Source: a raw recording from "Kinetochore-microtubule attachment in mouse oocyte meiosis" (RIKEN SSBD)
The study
The authors ask how the stability of attachments between kinetochores and microtubules is regulated in space and time during meiosis I in mouse oocytes, and whether it is linked to the stretching of bivalents (paired homologous chromosomes). Aurora B/C kinases and the phosphatase PP2A-B56 are among the regulators examined.

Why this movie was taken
It is one recording of a set made to follow PP2A-B56ε in live oocytes with or without monastrol, a kinesin-5 inhibitor that prevents normal bipolar spindle formation. The set mixes both conditions; which one this oocyte had is not recorded, despite the file name. Left: confocal fluorescence, a maximum projection of 25 planes 1 µm apart, so depth is lost. Green is 3mEGFP-PP2A-B56ε; magenta is not named and marks chromosomes or kinetochores. Right: transmitted light, middle plane only. Pixel 0.068 µm, field 30 µm. 44 frames about 15.1 min apart, 0 to 647.6 min; the stage at time 0 is not recorded. Eight frames are missing and black. Whole-field jumps are probably microscope re-centring. Images are smoothed, gamma 0.8, with fixed contrast per channel for this movie; bleaching is uncorrected. It was not chosen for what it shows.

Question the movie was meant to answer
Where is PP2A-B56ε relative to the magenta signal, and does its location or amount change over time?

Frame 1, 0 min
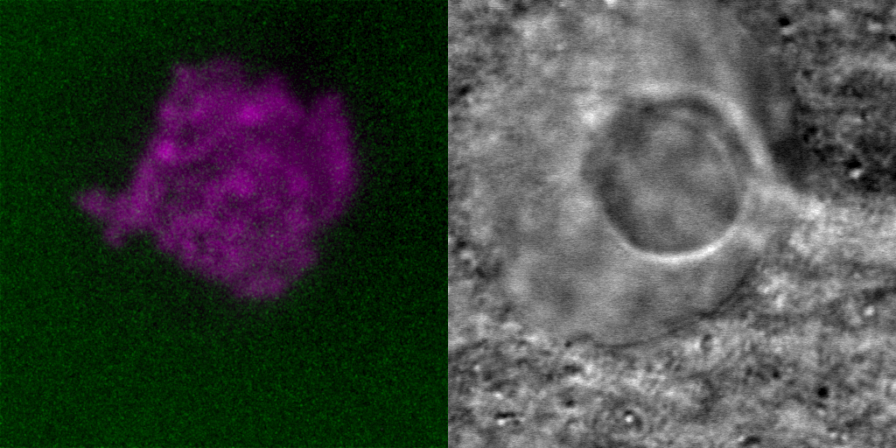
This is a mouse oocyte at the threshold of meiosis I. Its homologous chromosomes are paired as bivalents inside a large nucleus, the germinal vesicle. When the envelope breaks down, the chromosomes condense and microtubules assemble around them without centrosomes, using motors such as kinesin-5 to push the spindle into two poles. Kinetochores must then grip microtubules so that each bivalent is pulled both ways. From other work, Aurora B/C phosphorylates kinetochore proteins and loosens attachments, while PP2A-B56 opposes this, so recruitment of the phosphatase could help stabilise them. The movie asks when and where PP2A-B56ε gathers.

Here the nucleus is probably still closed. A smooth, granule-free nucleoplasm surrounds a prominent nucleolus about 10 µm across, and PP2A-B56ε is only about half as strong over the chromatin as in the surrounding cytoplasm, as expected if an intact envelope keeps it out, although a dark body pressing on one side of the nucleus may shade part of it. That pressure could also explain the angular, indented border, so the shape alone does not show that the envelope is collapsing. The second marker labels a broad, poorly condensed mass with a few brighter clumps, probably heterochromatin, so it reads as chromatin rather than kinetochores alone. PP2A-B56ε forms no foci on the chromatin, so kinetochore recruitment is not detectable yet.

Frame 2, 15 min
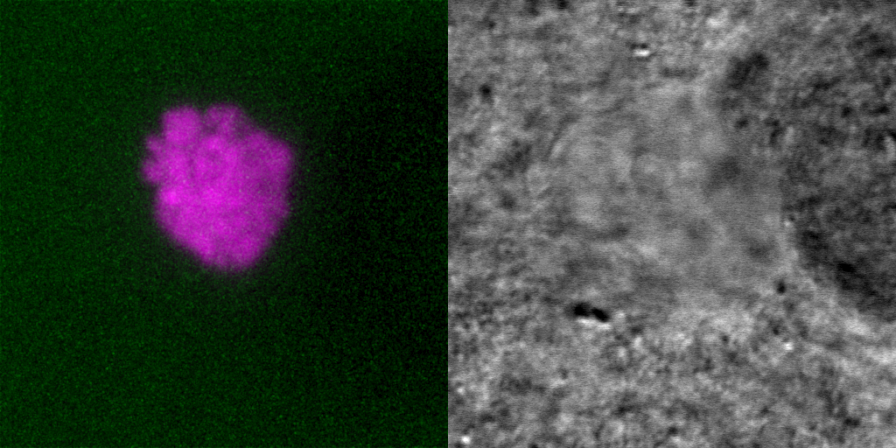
The oocyte has very probably completed nuclear breakdown and entered prometaphase I. The nucleolus and the sharp nuclear border are gone from the middle plane, leaving a granule-poor clearing that organelles have not yet filled. PP2A-B56ε, about half as strong over the chromatin as in the cytoplasm at 0 min, is now level across the two, as expected once the envelope opens and cytoplasmic protein floods in. The chromatin has also shrunk from about 14-16 µm across to a compact 10-11 µm cluster, so this is not just a focus change.

The marker brightens as the same DNA packs into less space, and rounded lobes at the cluster's edge are probably condensing bivalents. In other work, CDK1 activity disassembles the lamina and nucleolus and drives condensation, while the cytoskeleton helps gather the chromosomes; neither kinase nor filaments are labelled here. No bipolar arrangement is evident, as expected this early with or without monastrol.

PP2A-B56ε reaches the chromosomes but forms no distinct foci on them. Opening the nucleus has therefore not yet been followed by detectable kinetochore enrichment.

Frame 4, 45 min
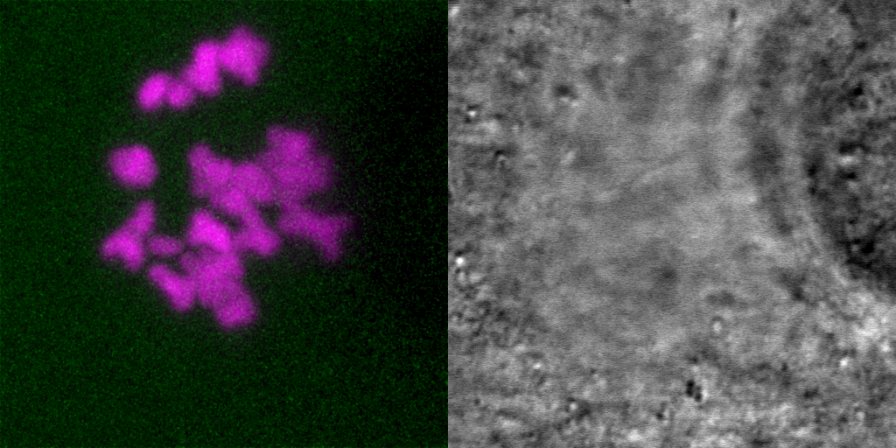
The oocyte is moving through early prometaphase I. Its bivalents have separated from the compact cluster and scattered, with the chromatin now spanning roughly 16 by 20 µm. Condensation has gone far enough to resolve compact bodies, and the angular, V-like outlines of some fit homologues held together by chiasmata, although several still overlap in projection.

Outward scattering suggests active pushing. In other work, a microtubule ball forms after nuclear breakdown and moves chromosomes to its surface before two poles are established. That is probably happening here: granules remain excluded from the clearing, which shows faint streaks that could be microtubules, though tubulin is unlabelled. The missing 30 min frame hides how the cluster opened. No two-pole alignment is visible, which cannot yet distinguish a normal oocyte from a monastrol-treated one.

PP2A-B56ε shows no distinct foci on the separated bivalents, so individualisation has preceded any detectable kinetochore enrichment. Because the signal is weak, low-level recruitment could be missed.

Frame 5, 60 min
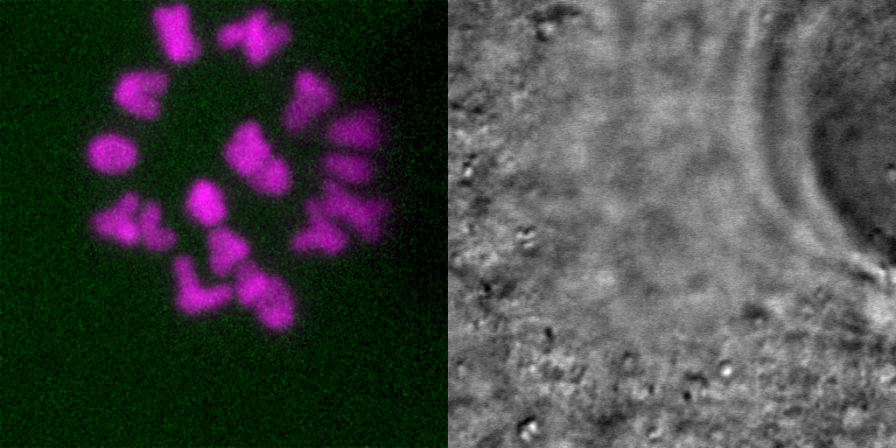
The bivalents have moved from clumps into an open, ring-like array around a largely empty centre, the pattern expected if a microtubule mass is carrying them to its surface. The outer edge has grown only slightly, to about 20 by 22 µm, so the main change is that neighbours have come apart. A few bivalents still lie centrally, but the projection cannot tell whether they are inside or on the top or bottom of a shell. In other mouse oocytes, chromosomes pass through a ring-shaped prometaphase belt around the forming spindle; this could be that belt or a rounder shell, so it does not yet reveal whether kinesin-5 is inhibited.

Condensation has probably continued too, since many bivalents now show compact V, cross or oval outlines. PP2A-B56ε still forms no resolvable foci on them, so any early kinetochore recruitment remains below detection. Bivalents near the curved boundary look dimmer, but PP2A-B56ε fades there too, which suggests optical shading rather than looser chromatin.

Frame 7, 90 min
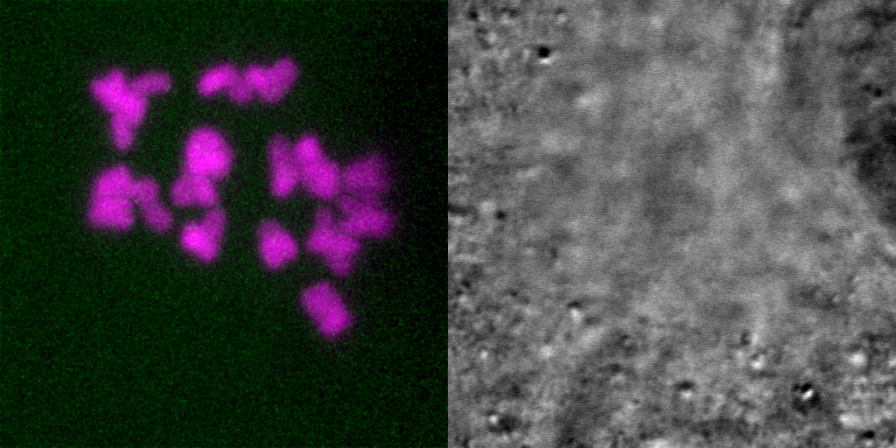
The bivalents are still being rearranged in prometaphase I, and the open ring has given way to loose groups, with several bodies now in the former centre and gaps along the old rim. The whole array keeps nearly the same reach, about 20 by 19 µm, so this looks like redistribution over or through a microtubule mass rather than further expansion or gathering onto a plate. A ring or shell that tilted could give the same projection, and the missing 75 min frame prevents individual bivalents from being followed.

The varied V, oval and lobed outlines share no common long axis, so there is no sign yet that opposed kinetochores are pulling bivalents along one spindle axis. This could be a normal early spindle or one held back by monastrol; the granule-poor clearing persists but shows no clear poles.

PP2A-B56ε remains diffuse, without detectable foci on the bivalents. Any early recruitment is still too weak to resolve here.

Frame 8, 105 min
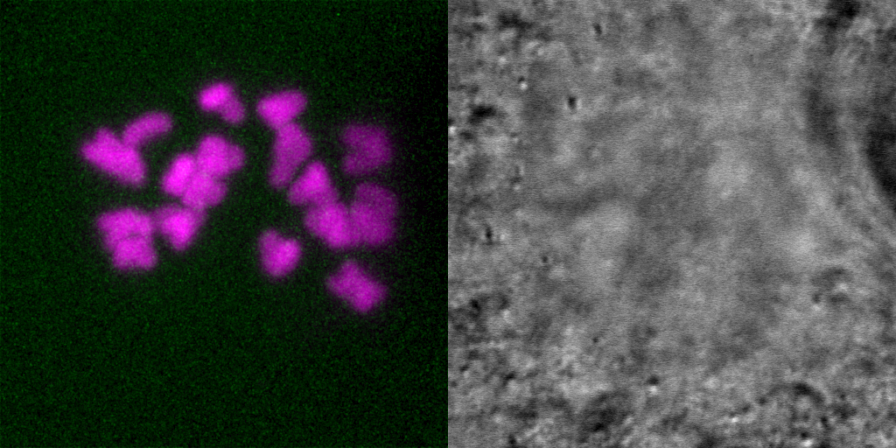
The bivalents are still moving in prometaphase I, and the array has become shallower without forming a plate. It keeps its long dimension, about 21 µm, but narrows across it from about 19 to 15-16 µm. Bodies on opposite margins have shifted inward, while one isolated bivalent on the inner side has barely moved. This unequal movement suggests local transport by microtubules or motors rather than whole-array drift alone. A forming belt could narrow this way, but tilting a shell would shorten its projection too, so one interval does not settle it.

Several bivalents have changed outline, probably through turning: the outlying body nearest the lower margin, if it is the same one, moved 2-3 µm and now shows a lobed, cross-like form. Orientations remain mixed, so there is no evidence of shared bipolar tension, and monastrol treatment remains undecided.

PP2A-B56ε now shows the first hint of gathering. About a dozen faint specks stand out on the bivalents, where one or two would be expected from noise and none stood out at 60 min. They appear about an hour and a half after probable nuclear breakdown, probably at or near kinetochores, and on compact bivalents without a common axis, so recruitment seems to begin without waiting for visible stretching.

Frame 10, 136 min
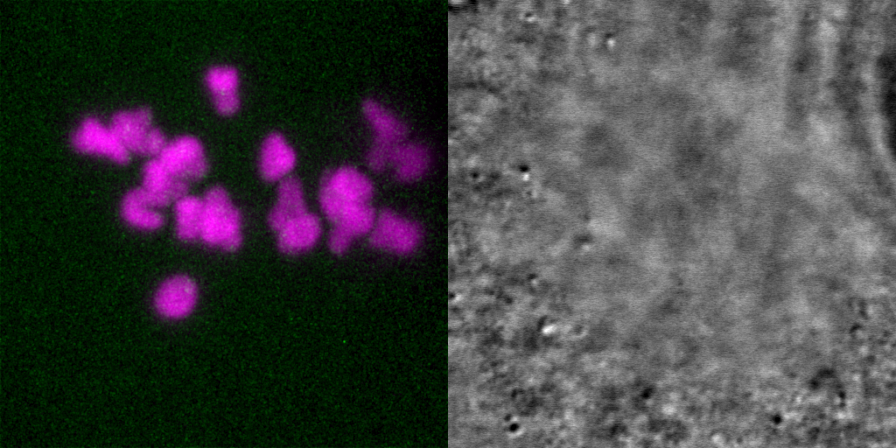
Most bivalents are drawing into a loose band while a few are left outside it. The main group is now about 10 µm deep, against 15-16 µm for the array at 105 min, and extends about 23 µm along its length. Bivalents at the far lower margin moved inward, while one near the opposite end separated and travelled roughly 2 µm further out; another remains outside on the opposite side. Such opposing movements point to separate microtubule or motor forces on individual bivalents rather than simple tilting, though rotation may contribute. A belt around an early spindle would look like this, but the uneven band and mixed orientations fit a monastrol-treated oocyte as well.

The faint PP2A-B56ε specks persist and multiply, from about a dozen at 105 min to nearly twenty, where about two would be expected from noise. One lies at the edge of the isolated oval body. Each is dim, but their steady increase on chromosomes supports real recruitment, probably at or near kinetochores, about two hours after nuclear breakdown and before bivalents share an axis.

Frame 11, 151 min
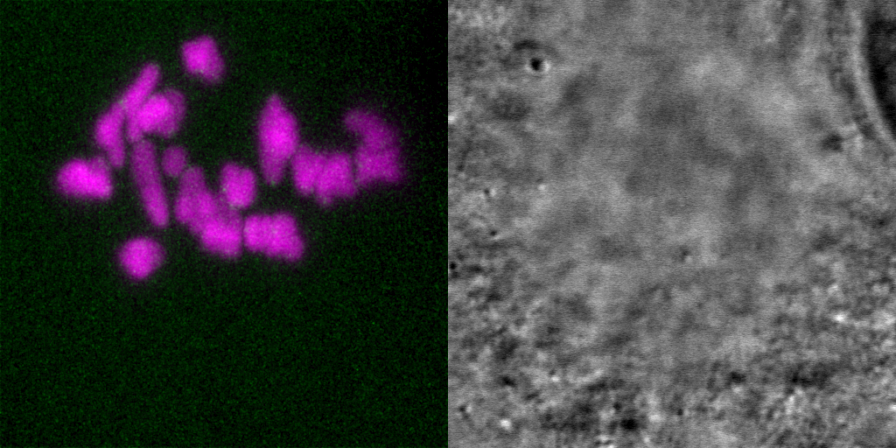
Some bivalents now appear to be under pulling force, although the oocyte has not gathered them onto a plate. Three have become rods or a spindle shape about 5-6 µm long, where most separate bodies at 136 min were compact. Their long axes lie within a few tens of degrees of each other and run roughly across the band, as expected if kinetochores of paired homologues are being drawn toward opposite sides. Turning from end-on to side-on could explain part of this. Other bivalents remain rounded or lobed, so any stretching is uneven. It leans toward two-sided attachment but does not exclude monastrol.

The main group has not tightened: it is now a looser, curved array about 13 µm deep, still roughly 23 µm long, with outlying bivalents on both sides.

PP2A-B56ε foci continue to gain in number and brightness, and about twenty or more now stand clear of the noise, including one at the tip of the spindle-shaped bivalent and one at the edge of a compact one. Mouse kinetochores sit near chromosome ends, so these places fit recruitment there. Because foci were already appearing on compact bivalents, visible stretching is not needed to start it.

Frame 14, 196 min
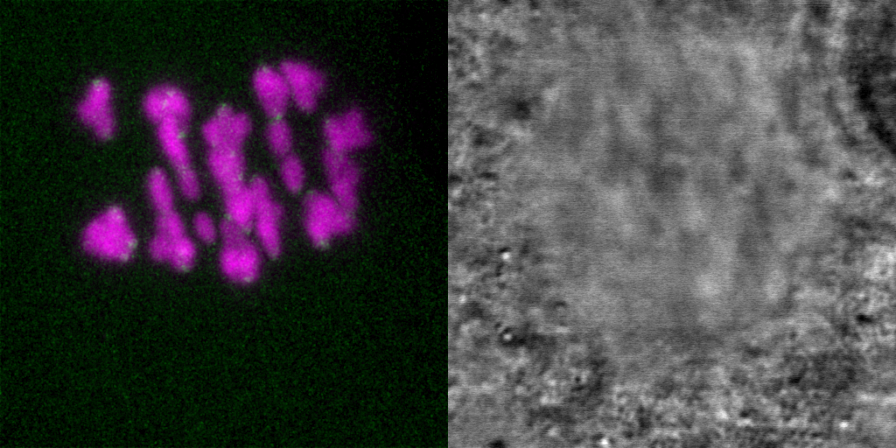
Most elongated bivalents now point the same way, so the oocyte has probably built a spindle that pulls homologous kinetochores toward opposite sides. At 151 min only three were stretched; now several are rods about 5-7 µm long, nearly parallel and running across the array. A few longer chain-like bodies may be two bivalents overlapping end to end, so their length is weaker evidence for stretch. Such a shared axis favours a bipolar spindle over a radial, monopolar one, which weakens the case for effective monastrol inhibition without excluding it. Congression lags behind: the bivalents remain spread over about 20 by 15 µm, with two outliers on one flank and no plate.

PP2A-B56ε recruitment is now convincing across the set. Roughly 30-40 small foci stand above the noise, approaching the 40 homologous kinetochores expected from a mouse oocyte's 20 bivalents, and many lie at tips or corners, including the end of one outlier and the corners of the other. Both number and place fit kinetochores or their neighbouring centromeres at mouse chromosome ends. The foci grow stronger as bivalents stretch, but they began before stretching was visible; whether either drives the other remains open.

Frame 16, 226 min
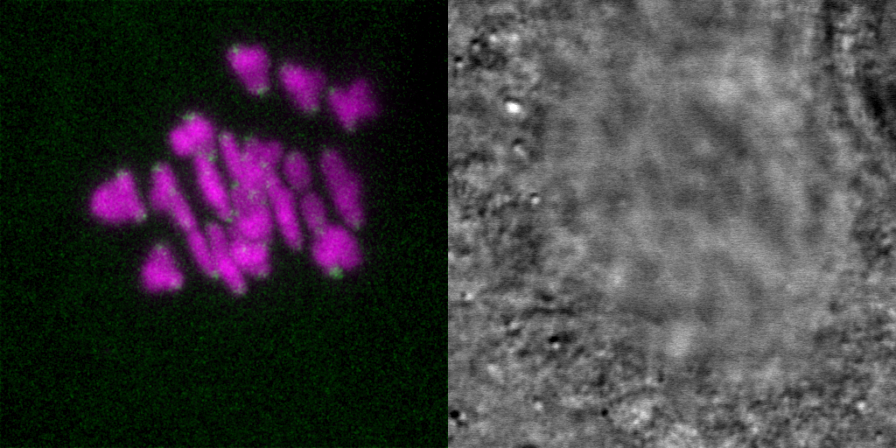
The oocyte is sorting its bivalents into two states: a denser central group under probable two-sided pull, and compact outliers not yet brought in. Central bivalents lie as near-parallel rods within about 14 by 12 µm, strengthening the case for a bipolar spindle. Congression remains uneven: a bivalent that had lain end to end with a thin one at the array's edge moved away over two intervals and now sits beside two other compact ones. On the opposite flank, an outlier approached the group and probably joined its edge. This suggests individual kinetochores or motors are still adjusting positions, though rotation could contribute.

PP2A-B56ε foci are clearer, now number about 40, as expected for two homologous kinetochores on each of 20 bivalents, and recur at rod tips. One compact outlier carries foci at opposite ends, about 3 µm apart, as expected for homologous kinetochores; another has a particularly bright focus at its edge. Recruitment therefore does not obviously require strong stretching or arrival at a plate.

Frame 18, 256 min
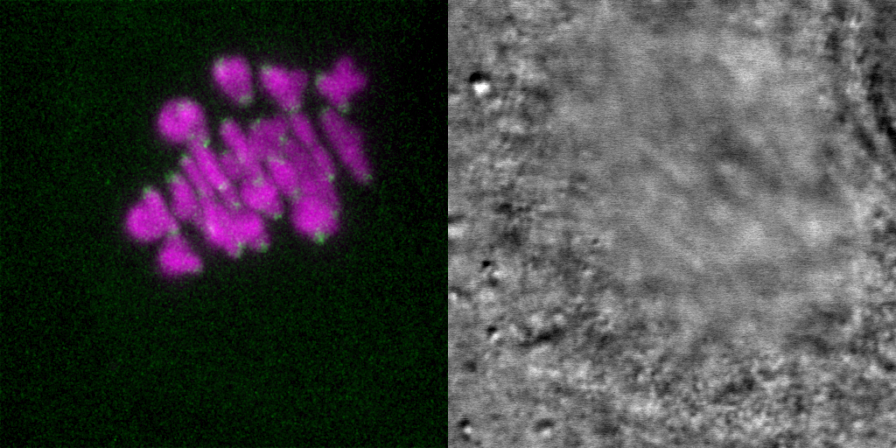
The oocyte is drawing its scattered bivalents together, although it still has no plate. The three compact outliers on one flank, separated from the central group by about 3 µm at 226 min, come closer over both intervals until the middle one meets the end of a central rod. On the opposite flank, the two outliers close from about 5.5 to 3.5 µm apart, mostly in the first interval. The whole array also turns about 10° with its parallel rods, as expected of one connected spindle. This further favours a bipolar spindle over effective monastrol inhibition, although a tilt could add to the apparent tightening.

PP2A-B56ε foci now mark many chromosome tips. Each of the three outliers carries foci at opposite ends, about 2.5-3.5 µm apart and nearly parallel to the rods, so homologous kinetochores have probably oriented along the spindle axis before the bivalents reach the middle or stretch strongly. One compact bivalent keeps its bright focus throughout, which argues against transient recruitment there.

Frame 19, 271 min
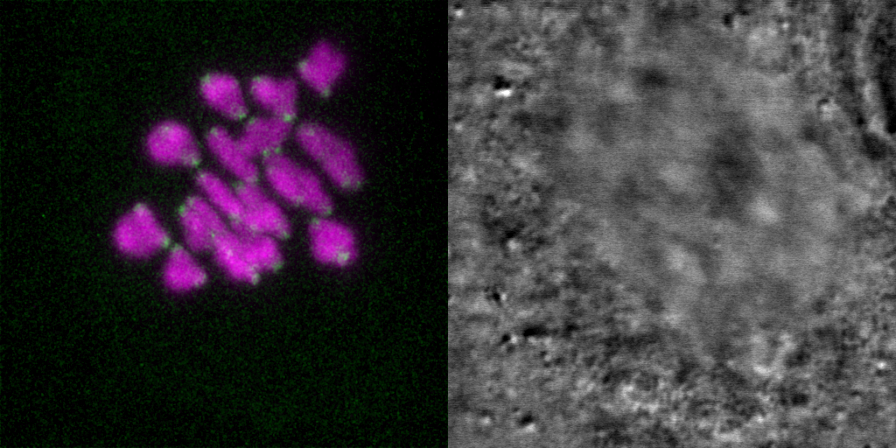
The oocyte keeps its bivalents lined up along a common axis but still does not gather them onto a plate; the tightening at 256 min has partly reversed. Gaps have opened between the central rods. One flank bivalent has moved about 2 µm further from its neighbouring rod, while the compact one with the bright focus has pulled clear on the opposite side. Rods and array turn together by roughly 10°, as expected of a connected bipolar spindle. Individual bivalents are thus still shifting within it, probably through unstable attachments or unbalanced motor forces, although a tilt could also unmask gaps.

Well-resolved rods remain about 5.5 µm long, so stretch has not clearly increased. PP2A-B56ε stays at their tips. The bright-focus bivalent, now isolated, shows a weaker focus opposite, about 3 µm away along the rod axis. Its homologous kinetochores are therefore probably aligned, yet it is displaced outward: recruitment and orientation alone have not secured congression.

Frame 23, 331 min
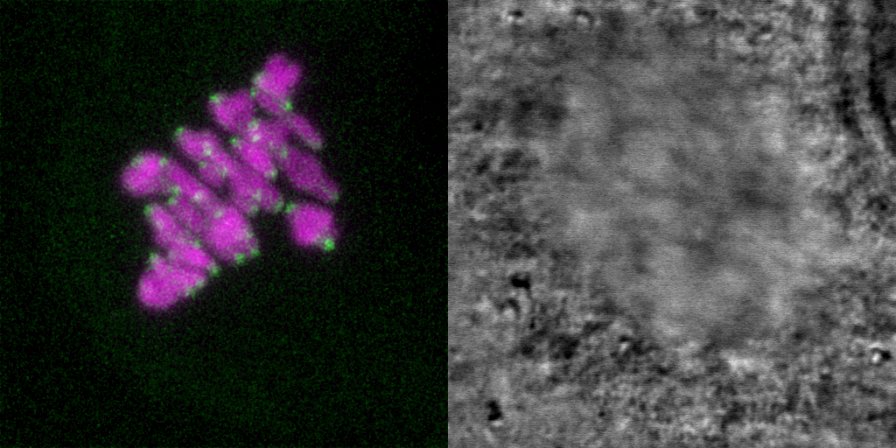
The oocyte is bringing its bivalents closer to a plate, though congression is still incomplete. The two compact bivalents on one flank steadily move about 3-4 µm along the rod axis, from a poleward offset to the end of the forming band, where they overlap. The gaps close and the array becomes a ladder of near-parallel rods, though overlap makes some look longer than they are. The shared axis persists for a further hour, which again favours a bipolar spindle over effective monastrol inhibition.

Congression differs between bivalents: the rounded one on the poleward side advances less and meets a rod, while the bright-focus bivalent stays near its outward position. Its two foci separate from about 3 to 3.6 µm, suggesting a little more tension, although turning toward the image plane could do the same.

PP2A-B56ε is brighter at many tips, especially at that bivalent's outer end, despite uncorrected bleaching, so high phosphatase can accumulate at a kinetochore of an uncongressed bivalent. A second, diffuse pool is also building along the chromosome arms: its excess over the cytoplasm roughly doubles in this hour. Chromatin marker density hardly changes and the cytoplasmic signal does not rise much, so neither bleed-through nor a general rise in the fusion explains it.

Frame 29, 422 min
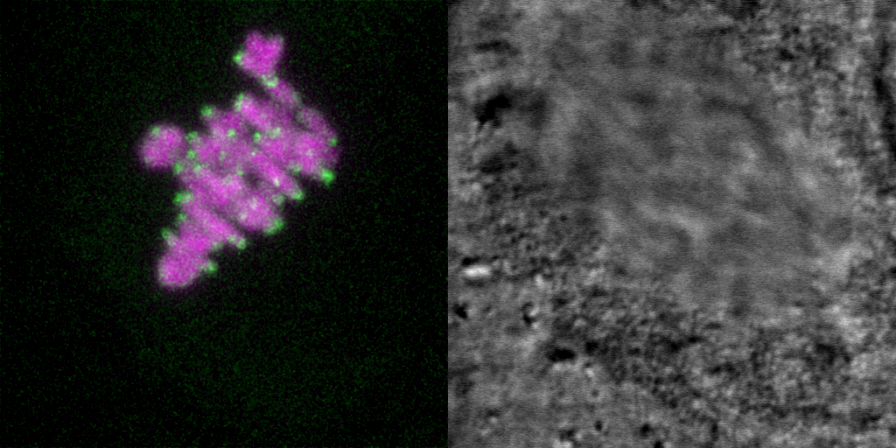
The oocyte has brought one of its persistent outliers into the band while others stay at the poleward side, so congression is still incomplete. The bright-focus bivalent, outward since 256 min, reaches neighbouring rods by 377 min and overlaps the band at 407 and 422 min. Its outer PP2A-B56ε focus remains among the brightest, so strong recruitment here precedes congression and outlasts it.

The rounded bivalent briefly overlaps the band, then lies beside it again. The end bivalent has separated toward the same pole, although its foci remain aligned with the rods. Kinetochore attachments are therefore probably still being adjusted despite shared orientation.

A thin, waisted rod about 6 µm long carries foci at its ends, as expected for homologues stretched against a chiasma. Faint fibrous streaks parallel the rods, further supporting a bipolar spindle, though tubulin is unlabelled.

PP2A-B56ε foci stand out modestly more than at 331 min, while the arm pool nearly doubles again with chromatin marker density unchanged. Tip phosphatase could stabilise attachments by opposing Aurora B/C, but attachment stability is not measured; in human cells B56ε shares a motif linked to Sgo2 binding at centromeres [PMC6398977], so some of this signal may serve cohesion instead.

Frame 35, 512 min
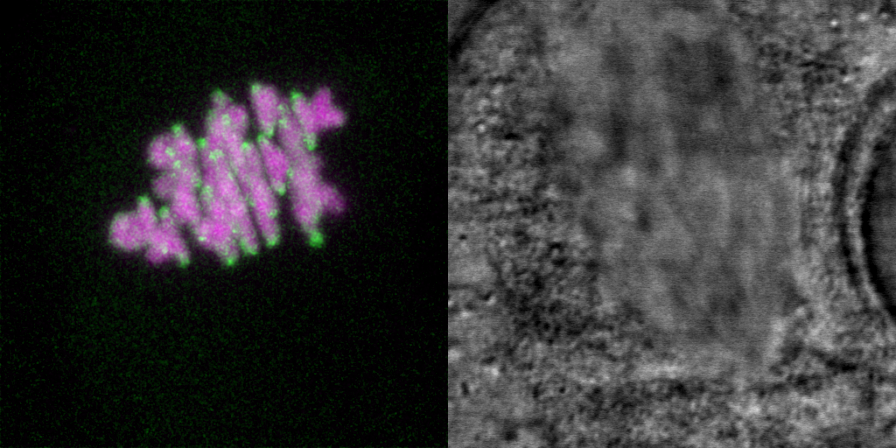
The oocyte has gathered nearly all its bivalents into a crowded metaphase-like band, but they are not level on a plate. By 467 min, the rounded outlier and the end bivalent have both joined a ladder of rods. Gaps and offset bodies reappear at 497 min, then the band closes again in a staggered array. Individual positions are probably still being corrected, although spindle tilt could contribute.

Rods and array turn together by about 30-35°, but the large inclusion swings around them in the same sense by a similar amount, so the whole oocyte is probably rotating and the turn says little about the spindle. Better evidence is the granule-poor clearing, now elongated along the rods and about 16 µm wide, which makes a bipolar spindle very likely and effective monastrol inhibition improbable.

Several rods reach 6-7 µm with PP2A-B56ε at their ends, consistent with homologues held under tension by chiasmata. On edge bivalents, foci face along the axis while unmarked arms bulge sideways. The foci stand out no more than at 422 min, so recruitment to tips may have levelled off. The arm pool keeps rising, by about 40%, with no matching rise in chromatin marker, so it is unlikely to be bleed-through. In other mouse oocytes the cohesin protector Sgol2, which binds PP2A, leaves arms as metaphase I is reached [PMC5457479]; this pool goes the other way. Homologues have not separated.

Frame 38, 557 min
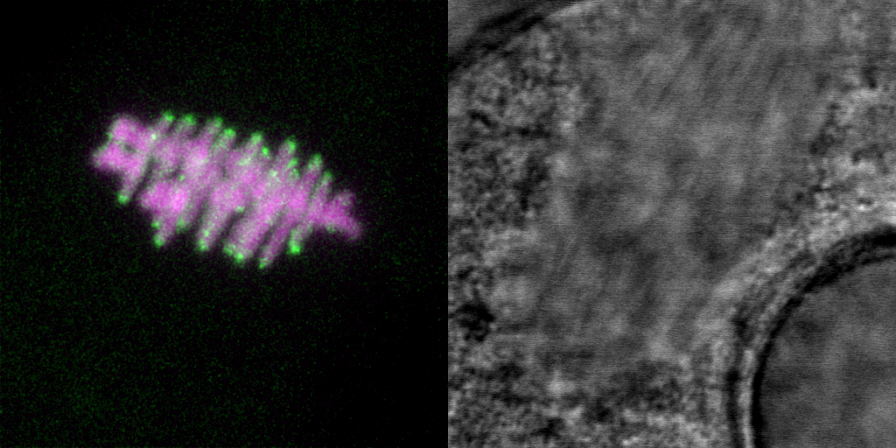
The oocyte has now gathered its bivalents into a recognisable metaphase plate. They are still on two levels at 527 min; most level out by 542 min, and the offset edge bivalents follow by 557 min. Depth along the rods falls from about 11 to 8-9 µm while the band stays about 18 µm long, although a more side-on view could add to this. PP2A-B56ε foci consequently form two facing rows, as expected if homologous kinetochores are pulled toward opposite poles. Fine fibres parallel to the rods, running beyond both rows, support a bipolar spindle.

The rods turn by about 50°, and the large round inclusion swings around them in the same sense, so the whole oocyte is probably still rotating and the turn itself says little about the spindle.

The brightest PP2A-B56ε focus persists at one rod end, and tip foci stand out about as much as at 512 min above arms whose diffuse signal is still slowly rising. High phosphatase at the tips fits stabilised attachments opposing Aurora B/C, but homologues remain joined: anaphase has not begun.

